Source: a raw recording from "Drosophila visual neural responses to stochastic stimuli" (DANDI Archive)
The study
The authors alter ion channel expression in single cell types of the fruit fly's motion-detection circuit and ask how the timing of these cells' signals relates to the speed tuning of the direction-selective T4 (light edges) and T5 (dark edges) neurons. Mi4 is one of the inhibitory inputs to T4.

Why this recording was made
It is one of many, covering manipulated and control flies. This living female carries RNAi against the calcium channel cacophony in Mi4. T4 and T5 in the optic lobe express GCaMP6f (brighter when calcium rises), imaged by two-photon at 930 nm. Left: fluorescence, fixed contrast. Right: dF/F against each pixel's 25th percentile in the clip, -59.2% (black) to +483.5% (white), dim pixels damped. The clip covers 0 to 59.69 s in 195 frames, each averaging 4 raw frames (raw frames 1-780 of 12762). Times assume 13 Hz; the series header says 3 Hz, taken to be an error. Stored frames appear already motion-corrected, so black margins and jumps can occur; 1 px smoothing, no bleaching correction. Stripes or uniform flicker are probably stray stimulus light. Scale and orientation are unknown. Visual stimuli were used in the session, but what was shown here is not stored. The clip was not chosen for its content and may be uneventful.

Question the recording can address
Does T4/T5 fluorescence change during this minute, and if so where and when?

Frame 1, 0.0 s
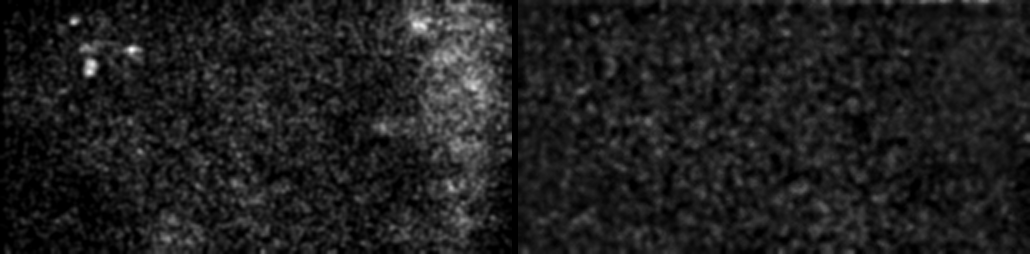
T4 and T5 neurons compute the direction of visual motion. From other work, T4 dendrites in the medulla collect light-edge signals and T5 dendrites in the lobula collect dark-edge signals. Both send axons to the four lobula plate layers, sorted by preferred direction. Each cell compares inputs from neighbouring points in space that differ in timing. Excitation reaches T4 mainly from Mi1 and Tm3, while GABAergic Mi4 inhibits it from one side of its dendrite, helping to suppress motion in the non-preferred direction. Cacophony is the pore-forming subunit of a presynaptic calcium channel, so its RNAi in Mi4 should weaken or reshape that inhibition, if the knockdown is effective. T5 lacks this direct input. The experiment asks how altered input timing affects speed tuning.

At the start, the T4/T5 population appears near its resting calcium level: dF/F is low and grainy throughout, with no patch standing out from the noise. Baseline GCaMP6f is strongest in a broad band along one side, probably neuropil packed with T4/T5 processes, and in a few compact spots on the opposite side, possibly cell bodies or neurites. Brightness here reflects indicator amount as well as calcium, so the band need not be active. T4 and T5 cannot be told apart in this frame.

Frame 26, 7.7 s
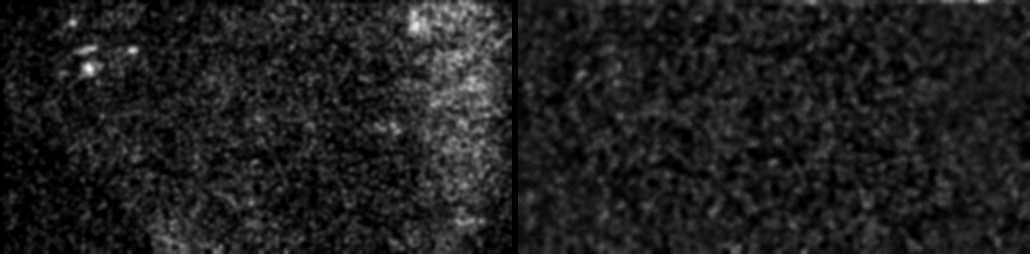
The T4 and T5 neurons stay near resting calcium through these first 7.7 s. No patch of dF/F rises above the grain and persists from one moment to the next, in the dim tissue or in the band, and the compact spots and the broad band keep their places with only flicker-sized changes in brightness. The overall light level is also flat, even in the corner without labelled tissue, so nothing in the clip suggests that the visual scene changed yet. The bright fringe along one edge of the dF/F map is probably a motion-correction margin, not active neurites.

In other work, T4 and T5 respond weakly to static or uniform scenes and strongly to motion in their preferred direction, so this quiet probably means that no effective motion reached these cells' receptive fields. Small or brief responses could still be lost in the noise. The quiet also says little about the Mi4 knockdown: weakened inhibition need not raise T4 calcium visibly when its excitatory inputs are not driven.

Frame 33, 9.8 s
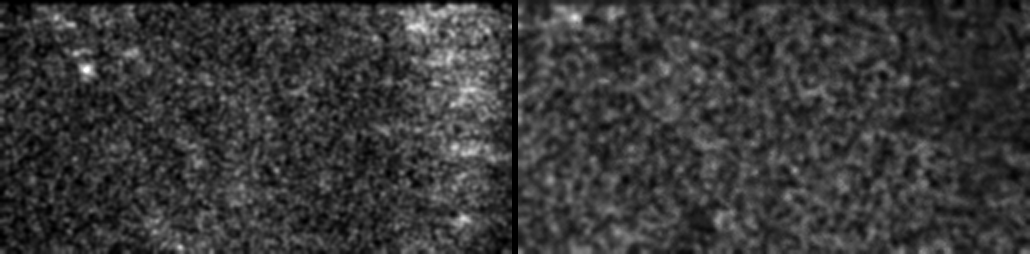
A small group of T4/T5 processes at the edge of the imaged field, just beyond the compact spots, gives a first, weak candidate response. Its dF/F stands out at 9.5 and 9.8 s above a rise that covers the whole field. It lasts two to three sampled moments, longer than photon noise should, but it lies at the field edge and is faint.

The field-wide rise, which begins gradually at about 8.3–8.6 s, is probably not calcium. It adds nearly the same amount of light everywhere, including the corner without labelled tissue. It therefore inflates dF/F most where baseline is dim and least in the band packed with T4/T5 processes. Stray stimulus light is the likely source, so the fly's display is probably becoming brighter, and doing so over seconds and not in one step.

The brain moves very little: the band and the compact spots stay in place to within the smallest resolvable shift, so their flicker is mostly noise and not loss of focus. Nothing yet links the edge patch to T4 or T5, or to Mi4 knockdown.

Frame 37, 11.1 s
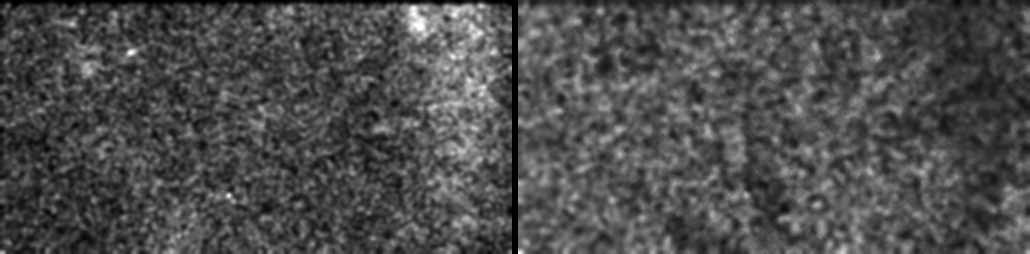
The T4 and T5 neurons return to showing no separable calcium response: the faint patch beyond the compact spots weakens by 10.2 s and is gone by 10.5 s. Meanwhile dF/F climbs steadily across the field, and by 11.1 s the added light has reached more than half of its eventual level. The increase is the same in labelled tissue and in the corner without it, as stray stimulus light requires and neural excitation does not. A display that brightens over several seconds could mean a light edge gradually filling it, although a slow fade would look alike and the stimulus is not recorded.

The two main compact spots brighten and fade from moment to moment, but the changes are nearly independent and carry little over to the next moment. Photon noise, with at most a very slight shift of the brain, accounts for them. A weak T4/T5 response could still be hidden beneath the growing background noise, and any effect on the Mi4 pathway cannot be read.

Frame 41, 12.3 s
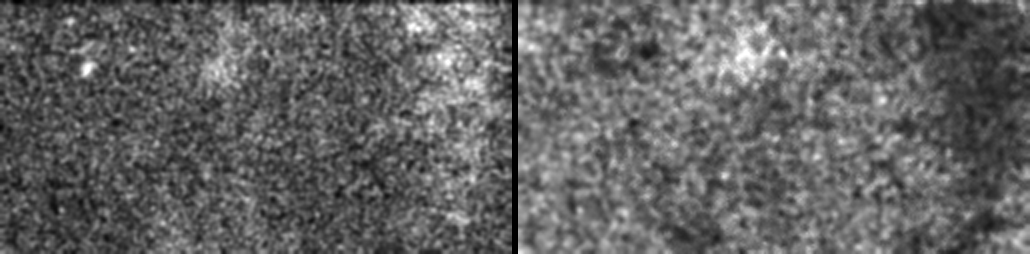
A small group of T4/T5 processes between the compact spots and the broad band is now responding, the first clear local calcium signal in this clip. A weak brightening appears at the field edge at 11.7 s. By 12.0 s it is a narrow streak in both raw fluorescence and dF/F, and by 12.3 s a broader patch whose brightest part lies farther in from the edge. Photon noise would not stay in nearly the same place across three sampled moments, and stray light adds equally everywhere and would not select this patch. GCaMP6f can rise this fast, so a local motion stimulus exciting neighbouring columns in turn is a good explanation.

Sideways tissue movement is a weak alternative, because the band and the compact spots hold position while the activity shifts by many times more than they do. A small change in depth is not excluded. The process-rich band shows no matching rise, so no population-wide response is evident. The background light is still rising, consistent with a display that is still brightening. Nothing yet identifies the patch as T4 or T5, or links it to Mi4 knockdown.

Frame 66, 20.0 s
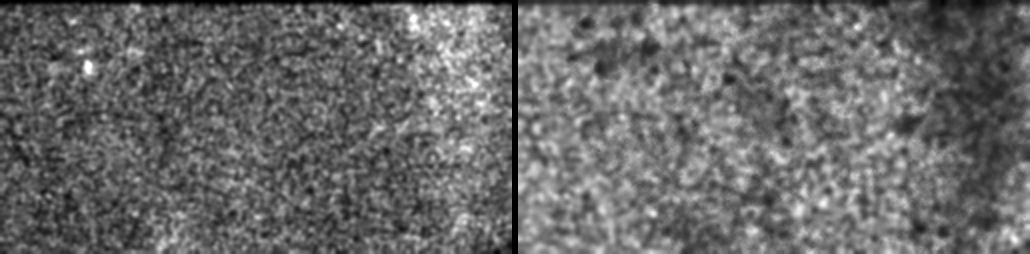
A calcium response travels inward through the dim T4/T5 tissue, ends at an intensely active site, and then the cells fall silent. The patch seen at 12.3 s fades, and weaker activity appears farther from the field edge at 12.6, 12.9 and 13.2 s. It is diffuse at 13.5 s, then at 13.8–14.2 s a compact site deeper in becomes very bright in both raw fluorescence and dF/F. It dims at 14.5 s and is gone by 14.8 s. The activity takes about 2 s to pass along its path, and the landmarks stay still. Neighbouring retinotopic columns excited in turn by a moving edge fit this order best, and the last fading over half a second or so suits GCaMP6f decay.

The background light reaches its plateau as this sequence finishes, then holds from about 14 to 20 s. If a light edge was filling the display, it had then probably finished crossing. In the steady light that follows, no patch rises and persists anywhere, and the process-rich band and compact spots stay low. Constant brightness alone therefore does not drive these cells visibly, as expected of motion detectors. Any effect of the Mi4 knockdown cannot be read from this fly alone.

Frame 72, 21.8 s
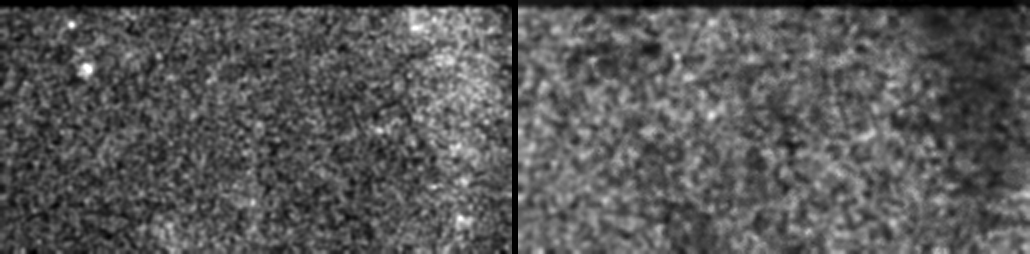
The T4 and T5 neurons still show no separable calcium response. What changes is the shared background: dF/F eases down across the dim tissue from about 20.6 s, and raw fluorescence darkens too. Calcium decaying in T4/T5 should be confined to their processes, yet the same loss of light occurs in the corner without labelled tissue. The fall is therefore withdrawn stray light, about a quarter of the added light being gone by 21.8 s. The display has probably begun to darken slowly, perhaps as a dark edge enters it, though the stimulus is not recorded. These cells give no visible answer yet, which could mean that any edge has not reached the part of visual space they view.

The compact spots, possibly cell bodies or neurites, flicker from moment to moment, and one is missing at 21.8 s as the dark margin widens. None stands out as a dF/F rise, so noise and slight brain movement are likelier than activity. A point that brightens at 21.2 s lasts one sampled moment and is probably noise.

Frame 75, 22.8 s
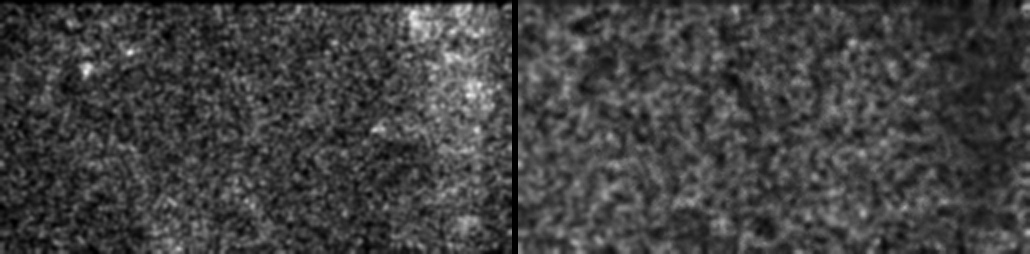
The T4 and T5 neurons still give no separable calcium response as the shared background keeps falling. Between 21.8 and 22.8 s about another quarter of the added light is lost, and the contrast in dF/F between the dim tissue and the process-rich band shrinks. A fall spread over a second or more could by itself pass for GCaMP6f decay, but the loss is the same in unlabelled background as in the labelled tissue, so withdrawal of stray light explains it. A display that darkens this slowly could carry a dark edge, to which T5 responds in other work, or could be dimming uniformly, which usually drives these cells weakly. Silence here cannot decide between them, because an edge excites only the columns it is crossing.

A small part of the band brightens in raw fluorescence at 22.5 s and looks more diffuse by 22.8 s, without a clear dF/F rise. The compact spots also keep trading brightness, so noise is likelier than local activity.

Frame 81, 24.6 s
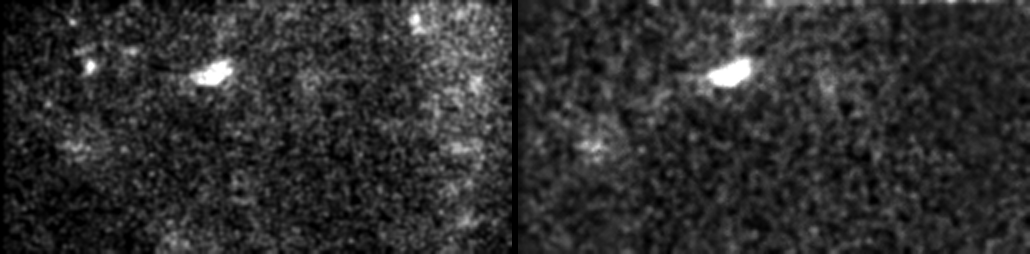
T4/T5 processes now give the clip's strongest calcium response so far, at several sites at once. Activity starts along the edge of the imaged field: nearest the process-rich band at 23.7 s, then in a broad patch midway to the compact spots at 24.0 s. At 24.3 s this patch reaches inward, and by 24.6 s a compact structure deeper in is intensely bright in both raw fluorescence and dF/F while the edge patch has largely faded. A weaker patch on the compact-spot side appears at 24.0 s and lies farther inward by 24.6 s. The patch on the band side also moves inward over the same second. Stray light would not select such places, and it keeps falling.

A moving edge exciting neighbouring retinotopic columns in turn explains this well, and the central activity starts down the same path, in the same direction, as at 12–14 s. This time the display is darkening, so a dark edge is likely. The band and compact spots shift by a tiny fraction of the distance the activity covers, which excludes simple sideways drift but not a change in depth. Neither T4 or T5 identity nor a Mi4 effect can be established.

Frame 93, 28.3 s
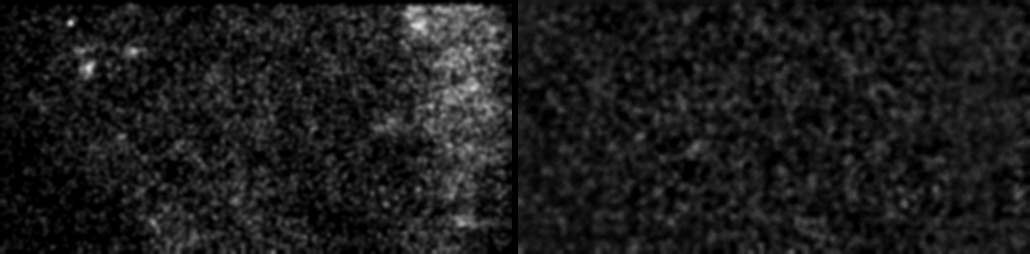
A travelling calcium response in a small part of the T4/T5 array is now clear. The intense activity at 24.6 s gives way to successive sites farther from the field edge through 25.8 s, then weakens at 26.2–26.8 s and is gone by 27.1 s. The patch nearer the compact spots advances inward over the same period, converging on the central path, and is lost by about 26.5 s. The front on the band side is last seen at 25.2 s. An edge crossing the fly's view would excite neighbouring retinotopic columns in this order, with separate fronts marking different layers or neuropils. The compact spots and broad band hold position, so sideways brain movement cannot explain it, though a depth shift is not wholly excluded.

The responding tissue was dim at rest, as sparse low-calcium GCaMP6f can be, while the bright band does not respond. The side fronts had no visible counterpart while the light was rising at 12–14 s, so they may belong to cells that prefer dark edges, as T5 does, but this is a guess from one passage of each kind. Afterwards dF/F stays low everywhere, and the stray light has gone too. A Mi4 effect cannot be read from this.

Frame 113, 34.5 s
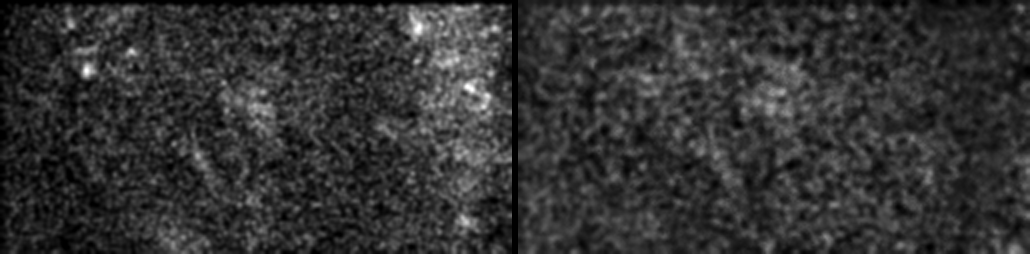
A local group of T4/T5 processes becomes active again after several seconds near rest, and the activity travels. dF/F is low through 32.6 s. At 32.9 s a small patch appears in the dim tissue between the compact spots and the broad band, well in from the field edge. It broadens at 33.2–33.5 s while shifting toward that edge, and becomes compact and intense at 33.8–34.2 s in both raw fluorescence and dF/F. By 34.5 s that site has dimmed to a broader, weaker patch. The direction is the reverse of the 24–26 s event, as if an edge now crossed the fly's view the other way. A faint narrow streak, probably a labelled neurite or layer, also appears. The compact spots and the band barely move, so sideways drift is excluded, though a depth shift is not.

Background light begins to return at about 33 s, close to the start of the response, and grows steadily through 34.5 s. It rises equally in tissue and in unlabelled background, as stray light does. A display filling with light while an edge sweeps over these columns would give both. How Mi4 knockdown shapes the response cannot be judged without the stimulus and a control.

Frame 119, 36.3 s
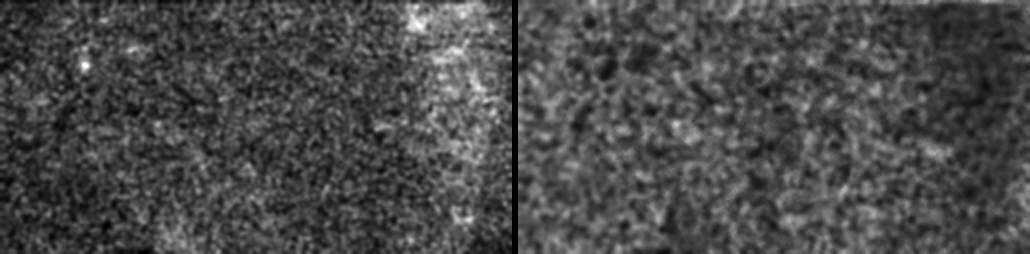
The activity seen at 34.5 s now travels through the dim T4/T5 tissue, supporting a response that passes between neighbouring columns. The patch shifts toward the edge of the imaged field at 34.8 s, becomes compact and intense near it at 35.1 s, reaches it at 35.4 s and is gone by 35.7 s. This runs roughly opposite to the 24–26 s event, as might happen if an edge crossed the fly's view in the opposite direction. The compact spots and broad band largely hold position, so sideways drift cannot explain the travel, although the patch may have left the field rather than decayed.

The narrow streak flickers through 36.0 s and is lost by 36.3 s. Its rise in dF/F suggests active processes, perhaps in another layer, but focus shifts could contribute. Background dF/F stays raised after both fade, so it is probably stray light and not their calcium. Neither preferred direction nor a Mi4 effect can be read from this.

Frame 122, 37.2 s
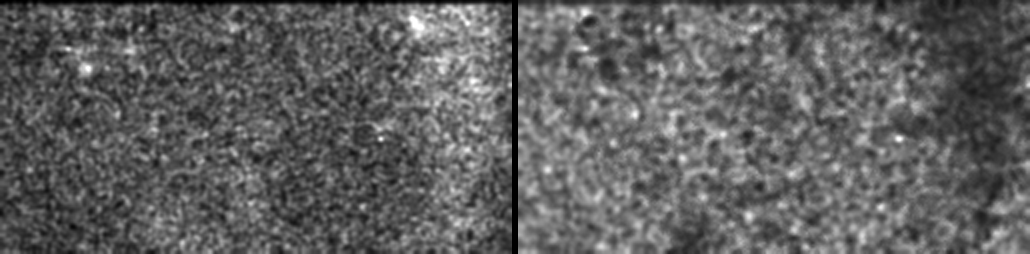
The T4 and T5 neurons give no strong calcium response after the travelling activity of 32.9–35.4 s. At most, a weak trace continues along the narrow streak that was active until 36.0 s: a small, faint patch on its line is barely visible at 36.3 s, a little clearer at 36.6 s and marginal at 36.9 s, slightly farther from the level of the compact spots, then lost in the grain by 37.2 s. Such a trace could be calcium decaying in this process or a last few columns responding, but it barely exceeds the noise.

Meanwhile the background climbs quickly, from about half to four fifths of its full level, while dF/F in the process-rich band and compact spots stays comparatively low. As before, equally added stray light explains this better than widespread T4/T5 excitation. If the display is brightening, that alone is not driving these cells strongly. This would fit their known preference for motion over uniform light, but the stimulus is unknown. The isolated bright points at 37.2 s have no precursor and are probably noise.

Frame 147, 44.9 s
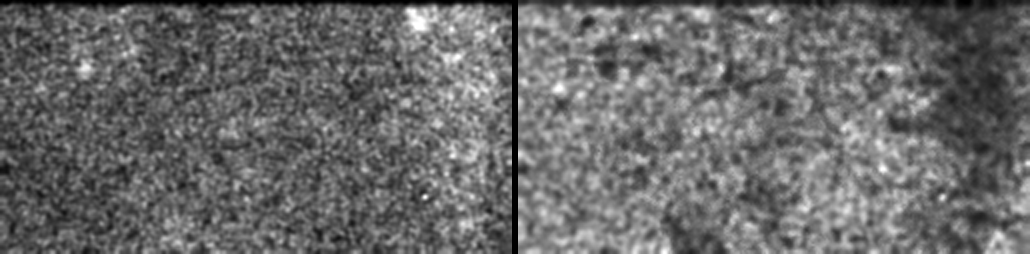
The T4 and T5 neurons remain without a clear calcium response through 44.9 s. The background finishes its climb and holds nearly steady from about 38.5 s, while dF/F in the process-rich band, the compact spots and a small patch of resting GCaMP6f at the field edge stays lower. Calcium in responding neurites should vary and decay, so this plateau fits continuing stray light from a display that probably remains lit. Single bright points, as at 42.5 s, do not persist and are probably noise. A weak flicker beyond the compact spots around 37.5 s barely exceeds it.

The three travelling responses so far all came while this background was changing: at 12–14 s as it rose, at 24–26 s as it fell and at 33–35 s as it rose again. Both steady plateaus have been quiet, with no patch lasting even two sampled moments at the strength of those events. Slow changes in a display's total light fit an edge sweeping across it, and steady light alone does not drive these cells, as expected for motion detectors that ignore constant brightness. The Mi4 knockdown's effect remains unreadable.

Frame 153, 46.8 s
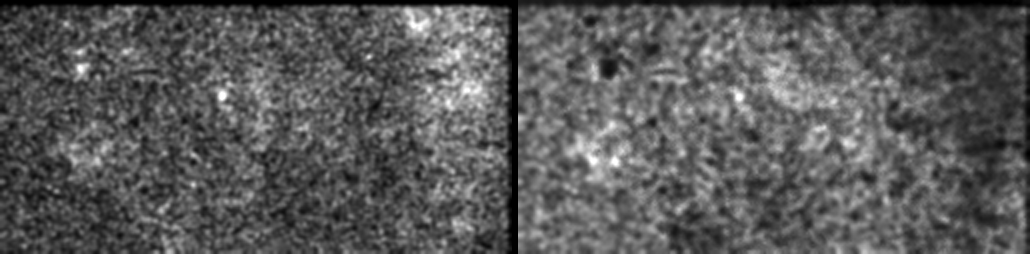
A fourth travelling calcium response crosses a small part of the T4/T5 array. Two faint patches appear deep in the dim tissue at 45.2 s, one central and one nearer the process-rich band. By 45.8 s a compact central site nearer the field edge is intensely bright in both raw fluorescence and dF/F. It has shrunk by 46.2 s, and by 46.5–46.8 s weaker, diffuse activity lies still closer to that edge. A fainter patch on the compact-spot side moves the same way from 45.8 s and is still active at 46.8 s. This ordered recruitment fits an edge exciting neighbouring retinotopic columns in turn. It runs toward the field edge, as at 33–35 s, and opposite to 12–14 and 24–26 s. The separate fronts may lie in different layers or neuropils.

The compact spots and the process-rich band hold position, so sideways drift cannot explain it. Background light has only just begun to ease when activity begins and has lost about a quarter by 46.8 s. A gradual darkening suggests a dark edge entering the display, though the stimulus is not stored. Cell identity and any Mi4 effect remain unknown.

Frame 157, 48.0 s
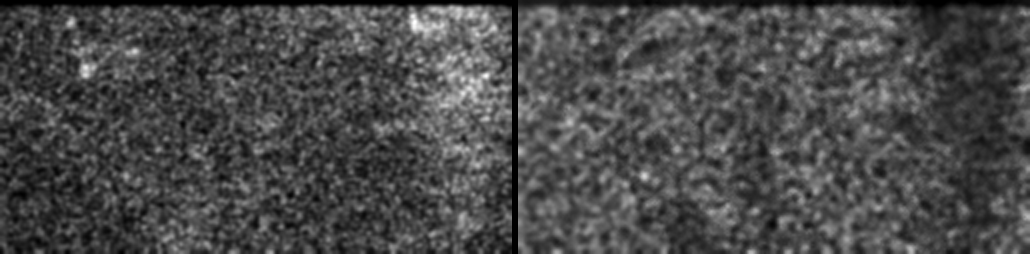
The fourth calcium response runs out toward the edge of the imaged field over about a second. At 47.1 s the diffuse central activity has moved toward the process-rich band, and by 47.4 s a weaker patch lies at the field edge. At 47.7 s a last patch is active at that edge near the band, and only a weak remnant of it is left by 48.0 s. The patch on the compact-spot side is barely visible at 47.1 s, then appears farther out on its own side at 47.4 s and is lost by 47.7 s.

The patches therefore spread apart as they advance, so the activity is not one straight front. They follow much the same paths that converged at 24–26 s, now in reverse order: the sites reached last then were reached first this time. Movement of the whole brain cannot produce this, and the compact spots largely hold position. A dark edge crossing the same columns in the opposite direction would, with separate retinotopic maps giving the separate paths. The fading probably combines calcium decay with activity leaving the field. Background light keeps easing, again equally everywhere. Cell identity and the effect of Mi4 knockdown remain unreadable.

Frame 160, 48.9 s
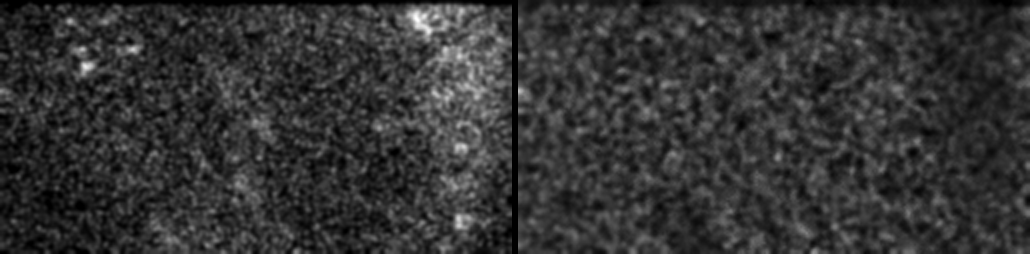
The T4 and T5 neurons show no new calcium response after the fourth event, while the shared background falls away. At most, a weak remnant of the last patch, at the field edge near the process-rich band, fades further. From 48.0 to 48.9 s the added light drops from about half to a quarter of its full level, and raw fluorescence darkens by the same amount in labelled tissue and unlabelled background. The dF/F contrast between the dim tissue and the process-rich band nearly disappears. As at 21–23 s, withdrawal of stray light fits this and calcium decay does not.

In raw fluorescence, a faint streak of labelled processes through the dim tissue is easier to see by 48.9 s, without a matching dF/F rise. Less background light probably unmasks their resting GCaMP6f. Small bright points in the band flicker and are not clear activity.

The fourth response came early in this darkening, whereas the 24–26 s response came late in its own. The same cells therefore do not follow overall dimming. An edge sweeping in opposite directions would reach one site early in one pass and late in the other, which would suit motion detectors, though the stimulus is unknown.

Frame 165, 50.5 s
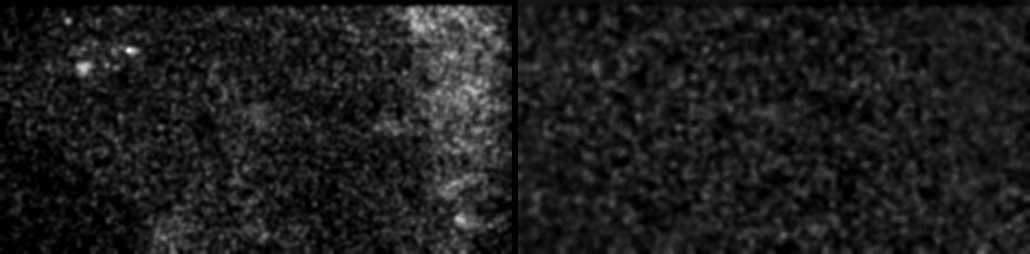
The T4 and T5 neurons return to a quiet state with no separable calcium response, while dF/F falls almost to its early resting level by 50.5 s. The decline is gradual and ends nearly uniform, and the process-rich band keeps its strong raw fluorescence while the dim tissue around it darkens. The light lost is the same in labelled tissue and in unlabelled background, so this is stray light being withdrawn and not the decay of shared T4/T5 calcium.

The faint streak of processes in the dim tissue is hard to follow from one moment to the next, because its resting GCaMP6f is close to the noise. It coincides with a structure that is also present in other dark, quiet periods, so unmasking of resting label explains it without calcium activity. The small resting patch at the field edge remains visible too. The compact spots still trade brightness without a dF/F rise, and the bright point at 50.2 s lasts one sampled moment, so neither is clear activity. Without a driven response, this interval does not test the Mi4 knockdown.

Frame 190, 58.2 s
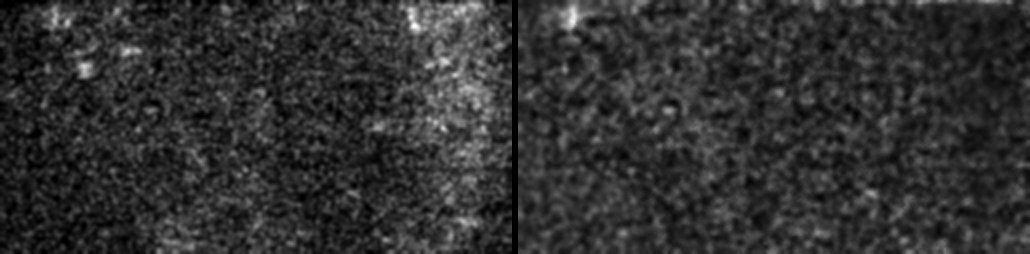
A small group of T4/T5 processes beside the compact spots is probably responding by 58.2 s, after a long quiet period. dF/F stays low and grainy through 56.9 s. Then a patch at the field edge, just beyond the compact spots, begins to brighten at 57.5 s, grows at 57.8 s and is stronger at 58.2 s in both raw fluorescence and dF/F. Over the same second the background starts to rise across the whole field, as renewed stray light would. Stray light alone would not pick out this patch.

The same place brightened weakly at 9.5–9.8 s, also soon after the background began to rise. A repeat at the same site and at a similar stage of brightening supports a visual response, perhaps of a few columns met early by a light edge. No such rise was seen there as the light fell at 21–26 or 45–50 s, which might suggest cells that prefer light edges, as T4 does, but the patch is faint and cut off by the field edge. The main spots hold position, so sideways drift is unlikely; a focus change is not excluded. Travel cannot be judged, and any Mi4 effect remains unreadable.

